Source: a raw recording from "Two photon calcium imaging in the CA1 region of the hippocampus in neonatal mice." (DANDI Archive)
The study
The authors image hippocampal area CA1 with a two-photon microscope in awake, head-fixed mouse pups 5 to 12 days old. They ask how the activity of pyramidal cells and inhibitory interneurons relates to the pup's own movements, and whether this changes with age.

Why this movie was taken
It is one of many recordings of spontaneous activity, not chosen for its content, and may be uneventful. The pup is a GAD-Cre mouse at postnatal day 8, imaged in the pyramidal cell layer. Virally expressed GCaMP6s (grey, brighter when calcium rises) is in both pyramidal cells and interneurons; the tdTomato channel identifying interneurons is not shown, so the two cannot be told apart by label. One panel, no printed clock or scale bar; 1 µm per pixel (nominal). The excerpt runs 0 to 59.36 s, 168 frames about 0.36 s apart, each averaging 3 raw frames, which blurs fast changes. Motion-corrected by the authors, edges trimmed, lightly smoothed, fixed contrast, gamma 0.8; body movements can still shift the focal plane. Recorded movements: twitches at 4.2, 29.4, 45.2-46.4 and 55.2 s; startles at 7.9 and 16.2 s; complex movements at 30.2-38.1 s.

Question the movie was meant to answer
How does fluorescence in CA1 cells vary over time, and does it have any relation to the pup's movements?

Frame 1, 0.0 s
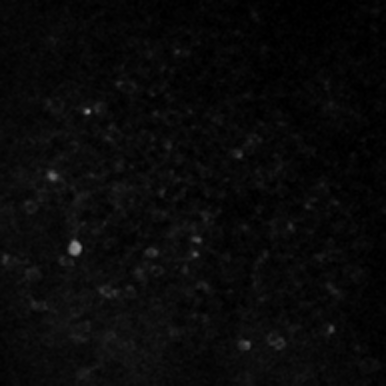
This is the pyramidal layer of CA1 in an awake eight-day-old pup, where densely packed excitatory pyramidal cells share space with scattered GABAergic interneurons. When a neuron fires, calcium enters through voltage-gated channels and binds GCaMP6s, which brightens within a few hundred milliseconds and fades over a second or more, so the signal is a slow trace of spiking. In other work on newborn rodents, twitches and startles send sensory feedback through the entorhinal cortex and often trigger bursts in CA1, while inhibition around pyramidal cell bodies is still maturing at about this age. The recording asks whether cells here brighten after the pup moves.

At the start, before the first recorded twitch at 4.2 s, the network looks mostly quiet: most cells are near the detection limit, and only a few stand out. Several dim somata appear as rings, as expected when GCaMP stays in the cytoplasm and out of the nucleus. One soma is filled and much brighter; it may be active, or may simply express more sensor, including in its nucleus. The small bright spots could be processes or the edges of out-of-plane somata. A single frame cannot separate activity from expression, and shape alone does not identify interneurons.

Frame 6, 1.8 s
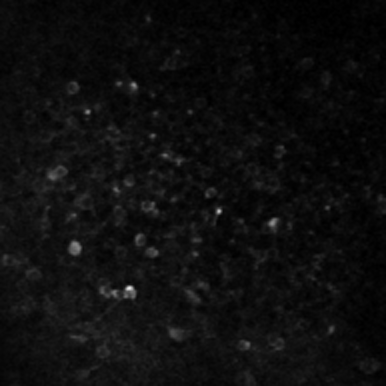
CA1 neurons are now firing without any recorded movement: the first twitch is still more than two seconds away, so movement is not the evident trigger, although anything before the excerpt is unknown. The whole field brightens steadily from 0 to 1.8 s as somata join one after another, a loose population event rather than a single synchronous volley. One near the middle rises by 0.7 s and is already fading at 1.8 s, another brightens strongly by 1.1 s, and a third jumps within a single frame at 1.8 s. These abrupt rises fit bursts of spikes in individual cells. A bright spot with a thin tail, new at 1.4 s, is probably a dendrite or a soma edge with its process.

No wave direction is evident, so shared input, perhaps from CA3 or entorhinal cortex, may be recruiting cells at different delays. A focal shift is a poor explanation, because several neighbouring cells stay unchanged. The filled soma dims slowly over the same interval, so it takes no part in this event and is probably clearing calcium from firing before the excerpt, on top of a high sensor level.

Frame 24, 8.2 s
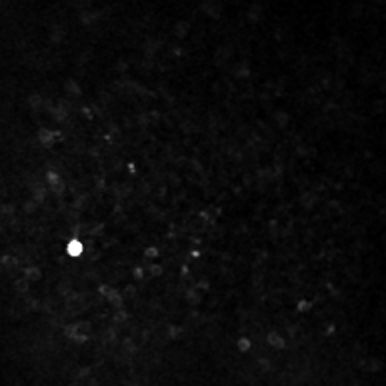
CA1 fires a population burst after the 4.2 s twitch, and the filled soma joins at its end. From 4.6 s somata brighten across the field, and about four times as many are active at 5.7 s as at 4.3 s, including a ring-shaped soma showing a process; the soma that was brightest at 1.8 s has faded by then. The earliest begin about half a second after the twitch and the peak comes 1.5–1.8 s after it, so sensory feedback spreading through the local circuit could drive this, but a similar though smaller event came at 1.8 s with no recorded movement.

The filled soma dims by roughly a third until 4.6 s, recovers from 5.3 s as the population rises, then jumps within one frame to saturation at 6.8 s, when short processes leaving the cell body also appear. Calcium probably rose in the proximal dendrites too as spikes spread back into them. Its rise precedes the 7.9 s startle, so feedback from that movement cannot have started it.

The field dims smoothly from 6.0 s, well before the startle, as expected for calcium clearance; the extra loss of ring outlines at 8.2 s is probably brief defocus from the startle.

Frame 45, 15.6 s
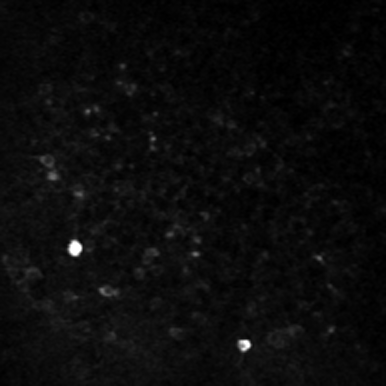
More CA1 cells light up after the 7.9 s startle: by 8.5 s ring-shaped somata stand out across the field, including a tight cluster of four near the middle, and most have dimmed by 10.0 s. A delay of about 0.6 s and this gradual fading fit a network burst driven by sensory feedback, though fewer than half as many cells take part as after the 4.2 s twitch. Several cells also look sharper than at 8.2 s, so some of the gain is tissue settling back into focus.

Firing then returns to individual cells with no recorded movement. One soma below the filled cell begins to rise at 11.4 s, jumps at 11.7 s and fades over the next three seconds or so with a small second rise at 13.1 s, as expected for bursts followed by slow calcium clearance and sensor unbinding. A small spot to the filled cell's right jumps at the same time. A soma that had stayed a dim ring in the same place jumps at 14.6 s and peaks at 14.9 s, before the 16.2 s startle, so calcium probably rose within an in-focus cell.

The filled soma stays saturated, but its processes fade and the saturated part of the soma shrinks by more than a third between 10.0 and 15.6 s, so its calcium is slowly falling rather than being held up by continuous spiking.

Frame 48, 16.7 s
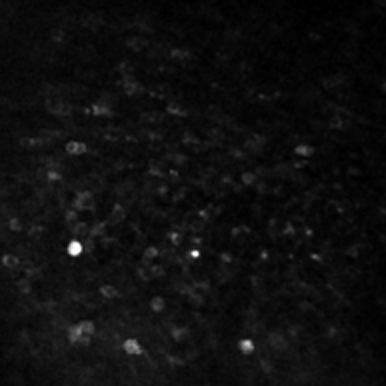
CA1 cells are probably starting a burst just as the 16.2 s startle moves the tissue. By 16.4 s several ring-shaped somata come into view, and by 16.7 s more appear, including a pair below the filled cell and a bright one beside them. Movement contributes: outlines blur at 16.4 s, and one ring above the filled cell looks doubled at 16.7 s, displaced by roughly half a soma within the averaged frame. The ring-shaped soma with a process, above the filled cell, also fades from view, but it was already dimming from 15.3 s, as is the cell that fired at 14.6 s, so calcium clearance in earlier cells together with new firing in others could explain much of the change in which cells are visible.

The best candidate for real firing is the small bright spot near the middle. It stays dim through 16.4 s, then jumps to near saturation while its immediate neighbour hardly changes. That timing, about half a second after the startle, would suit sensory feedback driving a burst. Slow decay in the newly bright cells would support calcium entry; abrupt loss as the tissue settles would favour a focal shift.

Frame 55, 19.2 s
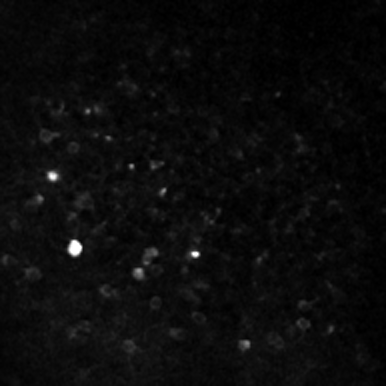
A burst following the 16.2 s startle now looks likely: many CA1 somata brighten together across the field by 17.1–17.4 s, then dim gradually until 19.2 s, losing half their signal in about a second. This is the pace of isolated bursts in quiet periods and suits calcium clearance better than an abrupt return to focus. The pair below the filled cell follows this course, and the small bright spot near the middle stays near saturation, supporting real firing there. The filled cell takes part too: the saturated part of its soma, which had been shrinking, more than doubles between 16.7 and 17.4 s. A ring-shaped soma with a process also appears at 17.1 s; it lies about 25 µm beyond the similar cell that faded before it, and dims slowly in place, so it is another recruited neuron.

A few cells join later. The soma above the filled cell stays dim through 17.1 s, jumps at 17.4 s and is near saturation by 17.8 s; a cell in the cluster to the right of the filled cell climbs more slowly, until about 18.1 s. A lag beyond a second suggests that local recurrent input, or separate spontaneous firing, recruited them rather than the first sensory volley. At 19.2 s another soma, far from the filled cell, becomes a clear ring while most others fade, possibly starting its own burst.

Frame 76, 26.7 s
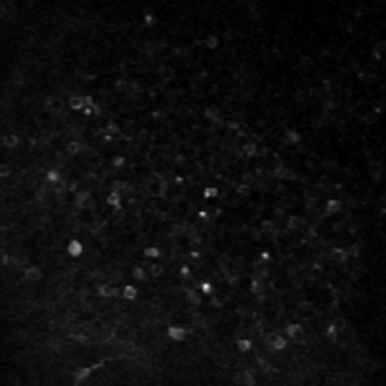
CA1 clears the calcium left from the post-startle burst, then begins firing again with no movement recorded since 16.2 s. The filled soma drops below saturation and dims smoothly through 26.7 s, while the soma above it and the bright spot near the middle fade too. Their gradual decline in fixed positions supports real calcium loss. The filled cell's slow fall probably reflects a large calcium load and perhaps heavy sensor expression, which buffers calcium and slows its clearance.

Around 22.7 s the population is near its quietest. Different cells then brighten in succession: a ring-shaped soma with a process and two small bright spots by 25.6 s, then several more somata by 26.7 s, when the first ring is already fading. A branched process far below the filled cell appears by 24.2 s and persists, probably a dendrite filling with calcium, or one drifting into focus. This build-up precedes the 29.4 s twitch by several seconds, so intrinsic or entorhinal drive probably recruits these cells, although movements too small to be scored remain possible.

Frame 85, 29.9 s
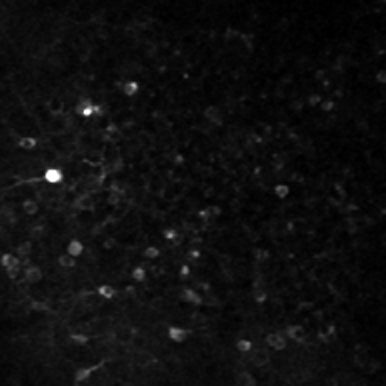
The CA1 soma above the filled cell fires a new strong burst, its second after the one at 17.4 s. It is still dim at 28.8 s, has clearly brightened by 29.1 s and saturates by 29.5 s, when a long process leading away from it also becomes visible, probably a neurite loaded with calcium by spikes. The main rise coincides with the 29.4 s twitch, so there is almost no time for sensory feedback to have driven it, and the rise at 29.1 s shows that the cell was already becoming active. Two ring-shaped somata nearby and a fine branched process also stand out by 29.9 s; nothing visible links that process to the bursting cell. The compact spot near the middle starts to brighten at 29.9 s, half a second after the twitch, which suits feedback better.

Other firing clearly precedes the twitch. As the cells active at 26.7 s fade, a small bright spot farther above jumps at 28.4 s, and its neighbour follows by 28.8 s, again suggesting spontaneous or shared drive. The filled cell and several distant somata hold steady, so focus alone cannot explain these rises, though it may bring some rings into view.

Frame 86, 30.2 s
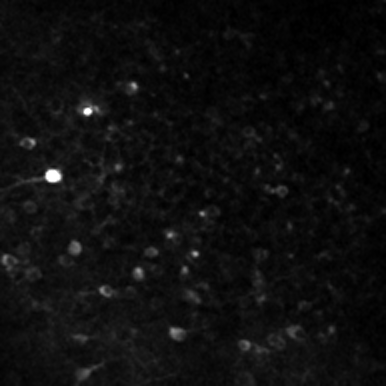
CA1 shows no new population burst as the complex movement begins at 30.2 s. The bursting soma above the filled cell stays saturated and its long neurite remains visible, so calcium from the burst around the twitch has not yet cleared. The small bright spot farther above is also still near saturation, while the filled cell and most somata hold their levels. The compact spot near the middle keeps brightening, continuing the rise it began after the twitch.

The other changes are small and mixed: faint rings and short segments appear beside existing somata in the lower and right parts of the field, while others dim. The fine branched process seen at 29.9 s weakens but can still be traced, a loss that ordinary calcium clearance could produce, so it remains a plausible active dendrite. A small spot newly visible nearby could be a cell starting to fire, or tissue beginning to move. Sensory feedback from this movement has had little time to act.

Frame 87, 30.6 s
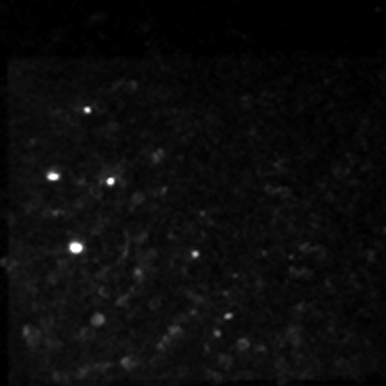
The pup's complex movement now displaces CA1 and disrupts this frame, so it offers no good evidence of new firing. The bursting soma and the small bright spot above it each seem to appear twice, with the same spacing and direction between copies, about 75 µm apart. That is too large and too exact to be tissue movement alone: the frame alignment has probably mistaken the bursting soma for the filled cell, because the copy lands exactly on the filled cell's place and the added blank margins follow the same direction. This gives a false impression that the filled cell burst. The filled cell itself probably appears farther down by the same step, at a moderate level like that at 30.2 s. The second small bright spot is likewise probably not a newly active cell.

The bursting soma and its partner spot still saturate despite this blending, so both probably retain high calcium from their bursts around the twitch. Other somata and the long neurite fade within one frame, too quickly and too widely for calcium clearance. Any response driven by the movement cannot be judged until the alignment recovers.

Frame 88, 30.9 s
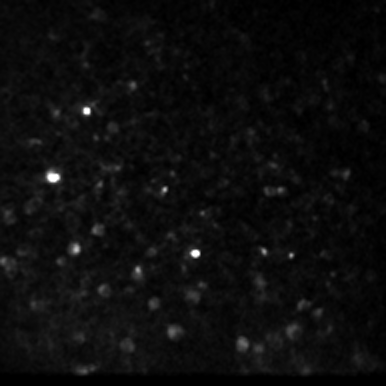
Several CA1 pyramidal-layer cells now stand out, but only the compact soma near the middle gives good evidence of firing. The doubled copies are gone and the filled cell is back in its place at a moderate level, confirming that the bright image there at 30.6 s was not its own burst. The tissue itself has not settled: one edge of the field is blank, so the image has been shifted to follow CA1, probably displaced by some 25 µm. The bursting soma and the spot above it remain saturated, as expected for calcium that has not yet cleared.

The compact soma jumps to saturation. It had been climbing since 29.9 s, after the 29.4 s twitch, and this step comes about 0.7 s after the complex movement began, so sensory feedback from either could be driving it. Rounded somata become distinct across the lower half of the field, possibly a wider burst. However, undoing the blend also restores brightness, and these cells look filled rather than ringed while the filled cell looks uneven inside, which suggests that the plane sits at a different depth in the displaced tissue. Gradual decay in fixed positions would favour a burst.

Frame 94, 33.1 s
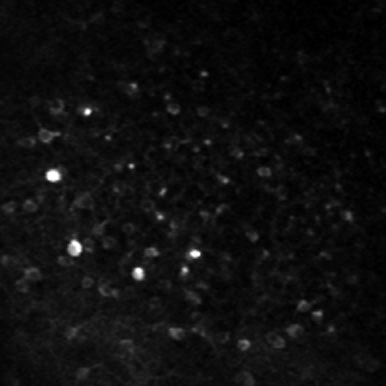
CA1 returns to nearly its earlier place and depth between 31.6 and 32.0 s, during the complex movement, and a group of cells then fires. Many rounded somata seen since 30.9 s keep their level to 31.6 s, then vanish or become rings with dark nuclei within one frame, just as the blank margin left by the displacement disappears. The plane was probably cutting their edges, so the broad burst suggested at 30.9 s is now less likely.

After 32.0 s the population itself brightens, reaching by 33.1 s the highest number of active cells since the startle burst at 17.4 s. The ring-shaped soma with a process, above the bursting soma, climbs over several frames to well above its level before the movement, which favours calcium entry over refocusing. The filled cell brightens abruptly at 32.0 s and its brightest part saturates; refocusing explains the jump, but it now exceeds its moderate level before the movement, so renewed firing is likely too. A soma to its lower right keeps brightening to near saturation until 32.7 s. The compact middle soma and the earlier bursting soma stay saturated throughout. With the movement still under way, sensory feedback is a likely drive for this wave.

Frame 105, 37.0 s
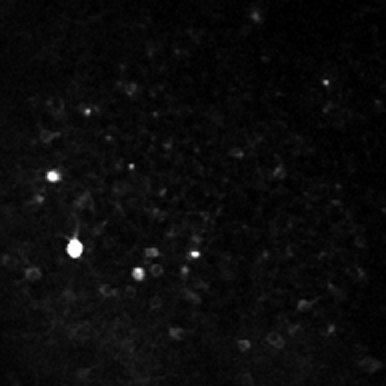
CA1 fires another wave near 35.2 s, still within the complex movement, and the filled cell fires a sustained burst. The cells active at 33.1 s dim over about a second, as calcium clears; then at 34.8–35.2 s the number of active cells roughly doubles before falling again by 37.0 s. The soma to the filled cell's lower right shows both phases: it fades steadily from 32.7 to 34.8 s, then climbs past its earlier peak by 35.9 s, as two separate bursts would produce. A soma below the earlier bursting soma jumps at 35.2 s and fades over about two seconds, suiting a brief burst. Tissue moves by only about 2 µm or less around 34.5–34.8 s, enough to dim the earlier bursting soma and the spot above it briefly, but not to explain these courses.

The filled soma is still unevenly bright at 33.8 s but saturates throughout by 34.5 s, and by 35.2–35.5 s short processes stand out from it, one of which remains clear at 37.0 s, as in its burst at 6.8 s. Calcium has probably entered its proximal dendrites too, which supports the renewed firing suspected at 32.3 s. Feedback from the movement could drive these cells. A distant small spot appears at 36.6–37.0 s, possibly a new burst.

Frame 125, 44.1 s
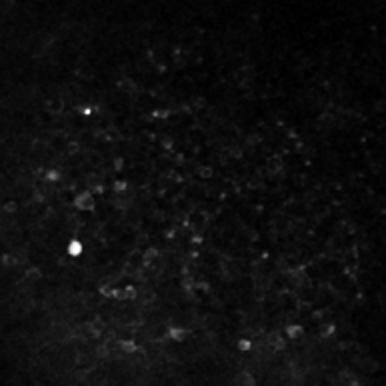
CA1 clears the calcium loaded during the complex movement, which ends at 38.1 s, then returns to scattered firing with no recorded movement until 45.2 s. The earlier bursting soma, the soma to the filled cell's lower right and the compact middle soma all fade over seconds without shifting, as expected for calcium clearance. The distant spot from 37.0 s also fades gradually, favouring a brief burst. The filled cell loses its processes and its saturated area shrinks steadily, though its centre still saturates at 44.1 s, so calcium there falls slowly.

From 39.8 s new cells fire in turn. The spot above the earlier bursting soma jumps and stays bright to 44.1 s, perhaps through repeated spiking, and a pair of small bodies to that soma's right follows by 40.5 s. A soma in the lower right of the field climbs from 40.5 s to a strong burst at 41.2 s, when a spot about 70 µm from the first one also jumps and then dims. In a row below the filled cell, somata join one after another from 41.2 to 44.1 s, possibly sharing local input. By 44.1 s many faint cells and a large angular soma stand out across the field, nearly twice as many active cells as at 43.4 s, so widespread activity is building before the next twitch.

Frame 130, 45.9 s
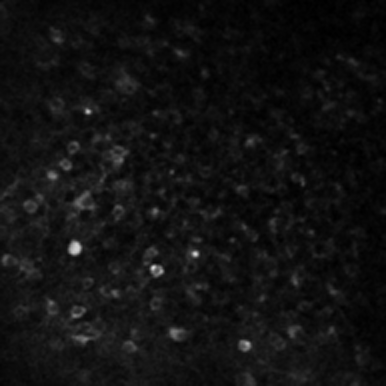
CA1 is already in a growing burst when the twitches begin at 45.2 s, and it strengthens after them. Before any recorded movement, at 44.4 s, a ring-shaped soma well above the filled cell brightens abruptly, and a small body with a process appears just above the filled cell and fades over the next second. About as many cells are active from 44.4 to 45.1 s as in the wave at 33.1 s, so spontaneous or shared input has started this without the twitch.

After twitch onset the number of active cells rises by more than half within a second. A soma to the filled cell's lower right emerges as a ring at 45.5 s and nears saturation by 45.9 s, when a compact spot farther right also jumps. Their delay of about 0.3–0.7 s suits sensory feedback. Other rings join at 45.9 s above and below the filled cell. The large angular soma above it barely changes after twitch onset, arguing against a field-wide focus shift, but blurred cells newly visible farther up may reflect a local depth change.

Meanwhile the filled cell drops below saturation, and the row beneath it and the spot above the earlier bursting soma dim, consistent with calcium clearance.

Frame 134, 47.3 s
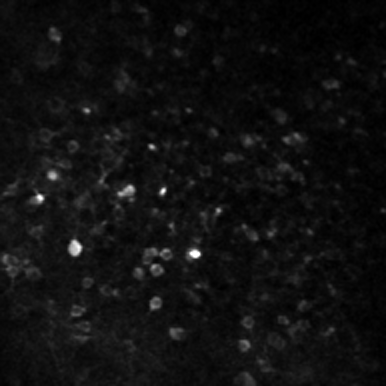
The burst around the twitches peaks in CA1 at about 46.2 s, the largest population event so far, while new cells are still being recruited; by 47.3 s, after the twitches end at 46.4 s, fading cells outnumber new ones. The compact spot to the filled cell's right saturates by 46.2 s and stays there, supporting strong, probably repeated firing. The soma below the lower-right ring climbs and holds, while that ring itself fades gradually, suiting a shorter burst and calcium clearance. From 46.6 s a soma above and right of the filled cell brightens, as does a body above and left of it that nears saturation by 46.9 s. Another small spot jumps only at 47.3 s. This spread of about two seconds from twitch onset suggests prolonged sensory input or local recurrent recruitment, not one synchronous volley.

Tissue depth may also change from 46.2 to 46.6 s, when a branched process sharpens beside the angular soma. The angular soma itself fades over more than a second, as calcium clearance would produce. Rings newly visible near the lower-right soma and in the upper right are weaker evidence of firing.

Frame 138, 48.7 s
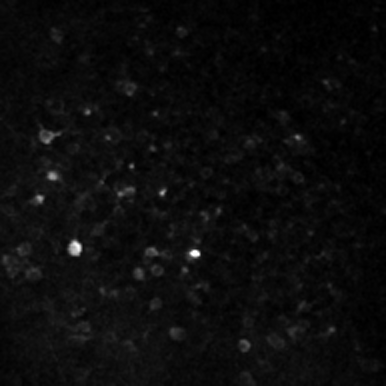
The burst around the twitches is now subsiding in CA1, and the cells active at 47.3 s clear their calcium at different rates. The soma above and right of the filled cell, the body above and left of it, and many rings dim over several frames without moving, as expected for calcium clearance. The compact spot to the filled cell's right stays saturated, probably from repeated firing or a large calcium load. One small spot higher up loses much of its signal by 47.6 s, and the cluster of four rings dims unevenly, so a slight depth change probably adds to the fading.

Against this decline, the ring-shaped soma with a process, well above the filled cell, fires a probable burst. A faint ring there until 47.6 s, it brightens sharply at 48.0 s, its processes showing too, and stays bright. Coming about 1.6 s after the twitches ended, this suits late recurrent recruitment or spontaneous firing better than direct sensory feedback.

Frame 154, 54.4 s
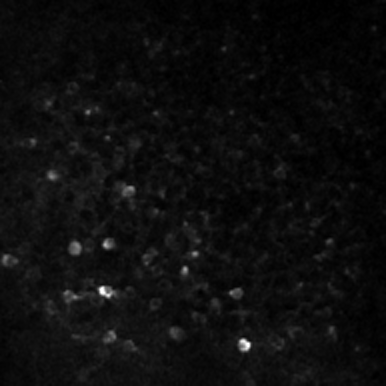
CA1 finishes clearing the calcium from the twitch-related burst, reaches a lull near 50.5 s, then starts firing again with no movement recorded since 46.4 s. The ring-shaped soma with a process fades gradually in place, supporting the brief burst suspected at 48.0 s. The compact spot leaves saturation and keeps dimming, as the filled cell also does, consistent with slow clearance of large calcium loads.

New firing passes from cell to cell. A soma far below the compact spot jumps at 50.8 s, dims by 53.0 s, then jumps again to saturation at 53.3–53.7 s, probably from two bursts. The small body just beneath the compact spot jumps at 52.6 s, peaks by 53.3 s and fades. In the row below the filled cell, somata rise from 51.5–51.9 s; one of them eases, then saturates at 54.0 s, and a soma beside the filled cell appears at 54.4 s.

The diffuse signal between cells also rises at 54.4 s, perhaps reflecting neuropil activity, though a depth change could contribute. This build-up precedes the 55.2 s twitch, so feedback from that twitch cannot explain it; intrinsic or entorhinal drive is likelier.

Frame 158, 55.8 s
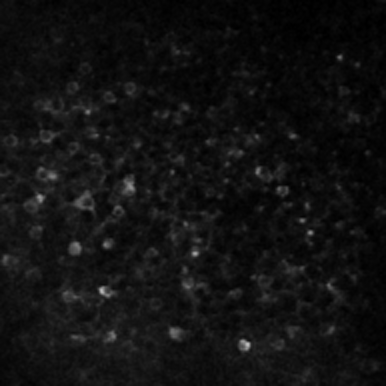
CA1 is building a population burst that begins before the 55.2 s twitch and continues through it. Ring-shaped somata emerge above and to the right of the filled cell from 54.7 s, and the number of active cells nearly doubles between 54.4 and 55.1 s, so sensory feedback cannot have started this. It keeps growing after the twitch and by 55.8 s approaches the size of the burst at 46.2 s, so feedback may have added to drive already under way. The large angular soma gradually returns with its processes, as it did when the population was active at 44–46 s. The filled cell holds steady and cells stay in place, so a depth change alone is an unlikely explanation, although it may help some rings into view; the soma above and right of the filled cell turns hourglass-shaped at 55.5 s, probably as an overlapping neighbour brightens or enters focus.

After the twitch, a small spot above and left of the filled cell jumps at 55.8 s, and a ring far to the right brightens from 55.5 s; both could be feedback-driven bursts. Meanwhile the bright soma in the row below the filled cell and the compact spot fade until 55.5 s, as calcium clearance would produce.

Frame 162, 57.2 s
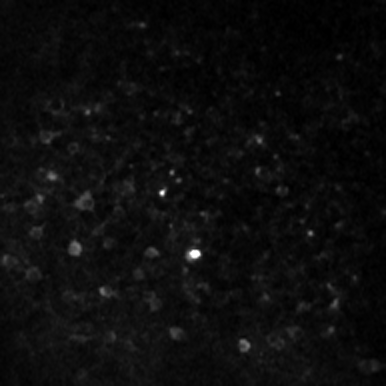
The CA1 population burst around the 55.2 s twitch peaks at about 56.2 s and then subsides, while a compact soma near the middle of the field fires strongly. Nearly as many cells are active at the peak as at 46.2 s. The hourglass pair, the angular soma and many upper rings then dim over about a second in fixed positions, and the spot that jumped at 55.8 s also fades, at the pace of calcium clearance rather than sudden defocus. The filled cell holds steady. A pair of rings below and right of the filled cell comes and goes, so depth may shift a little as well.

The compact soma begins to rise at 55.8 s, jumps to saturation by 56.2 s and stays there through 57.2 s, far above its neighbours, so calcium entry explains it better than focus. A small body with a short process, above and left of that soma, follows: faint at 56.5 s, it brightens by 56.9 s and holds. The delays allow sensory feedback with later local recruitment, but the population was already active before the twitch, so shared spontaneous drive is equally possible.

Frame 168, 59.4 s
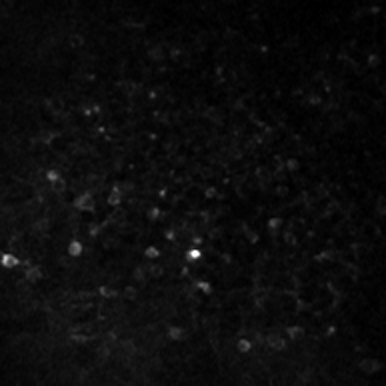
CA1 ends the excerpt with single cells firing in turn and no movement recorded since the 55.2 s twitch. The strongest new burst is in a soma to the filled cell's left: dim through 58.6 s, it jumps at 59.0 s, showing a short process, and holds. Its neighbour dims slightly and the filled cell barely changes, favouring calcium entry over refocusing. Almost four seconds after the twitch, local or spontaneous drive is likelier than direct feedback.

A soma below the compact middle soma jumps at 58.3 s and is already fading by 59.4 s, and small bodies above and left of the compact soma join by 58.6 s. These neighbours may share local input, but a ring emerging beside the angular soma at 59.4 s could reflect depth change.

The small body with a process fades gradually, as after a brief burst, while the compact soma begins to lose saturation. Overall, shared activity tends to rise after movements here, but some of it starts before them and much firing needs no recorded movement.

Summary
CA1 in this eight-day-old pup works as a shifting network in which sparse single-cell bursts alternate with population bursts: a neuron fires, calcium enters, GCaMP6s brightens within a frame or two, and the signal halves in about a second in most cells. At 0.0 s few cells stand out; by 1.8 s scattered somata were firing without recorded movement. Many somata then brightened from 4.6 to 6.0 s, after the 4.2 s twitch, and the filled soma burst at 6.8 s and stayed saturated past 19 s, with a probable second burst at 17.4 s.

A smaller group brightened after the 7.9 s startle and a large one at 17.1–17.4 s after the 16.2 s startle, leaving a lull near 22.7 s. Individual firing resumed before the 29.4 s twitch. Early in the complex movement (30.2–38.1 s) tissue displacement hid most activity until 32.0 s; then cells fired in waves near 33.1 and 35.2 s, and the filled cell burst again.

After a scattered phase, activity built up from about 43 s and peaked at 46.2 s, around the twitches. It lulled near 50.5 s, rebuilt before the 55.2 s twitch to a second large burst at 56.2 s, and ended with individual bursts at 59.0 s.

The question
The movie answers this partly. CA1 fluorescence varies from cell to cell, with abrupt rises, slow declines and changing participants. The five largest population bursts, peaking near 5.7, 17.4, 33.1, 46.2 and 56.2 s, all followed or accompanied movement. Around the six recorded twitches and startles taken together, active cells increased more than at about 99% of shifted times, although the 7.9 s startle and 29.4 s twitch had weak effects. The earliest cells lag by roughly 0.3–1 s, which allows sensory feedback; in neonatal rats, somatosensory stimulation evokes hippocampal bursts after about 0.2 s in a third of trials [PMC10217913].

However, the bursts at 46.2 and 56.2 s were under way before their twitches, and firing at 1.8, 11.7, 25.6–28.8, 39.8–44.1 and 59.0 s has no recorded movement at its start, so movement is not required. In another minute recorded from the same pup, five twitches showed no such relation and the largest burst was far from any twitch. Displacement confounds 16.4–16.7 and 30.6–32.0 s, but cells in the population bursts dimmed at the same pace as cells firing in quiet periods, so calcium explains most of those bursts. A few events in one pup cannot establish coupling, its dependence on cell type, or any change with age.

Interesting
1. A compact soma near the middle of the field may follow movement unusually often. Dim at 0.0 s, it starts to rise at 5.3, 8.5, 16.7, 29.9, 45.9 and 55.8 s, about 0.5–1.1 s after each of the six recorded twitch or startle onsets, and shows no comparable rise away from movement. It could receive strong sensory input or be an interneuron. Confidence is moderate, because it was picked out after the fact; longer recordings, shuffled movement times and the tdTomato channel would test this.

2. The filled soma stays bright for many seconds after bursts, while its saturated area shrinks smoothly, suggesting slow calcium clearance or sensor overexpression more than continuous spiking. The long signal is clear, its cause is not. Unsaturated imaging with cell-attached recording would separate these.

3. Firing builds up before the twitches at 29.4, 45.2 and 55.2 s. It could reflect a shared change in arousal, unscored small movements or chance. Confidence is low; many twitches, muscle recordings and a calcium-independent focus reference would test it.

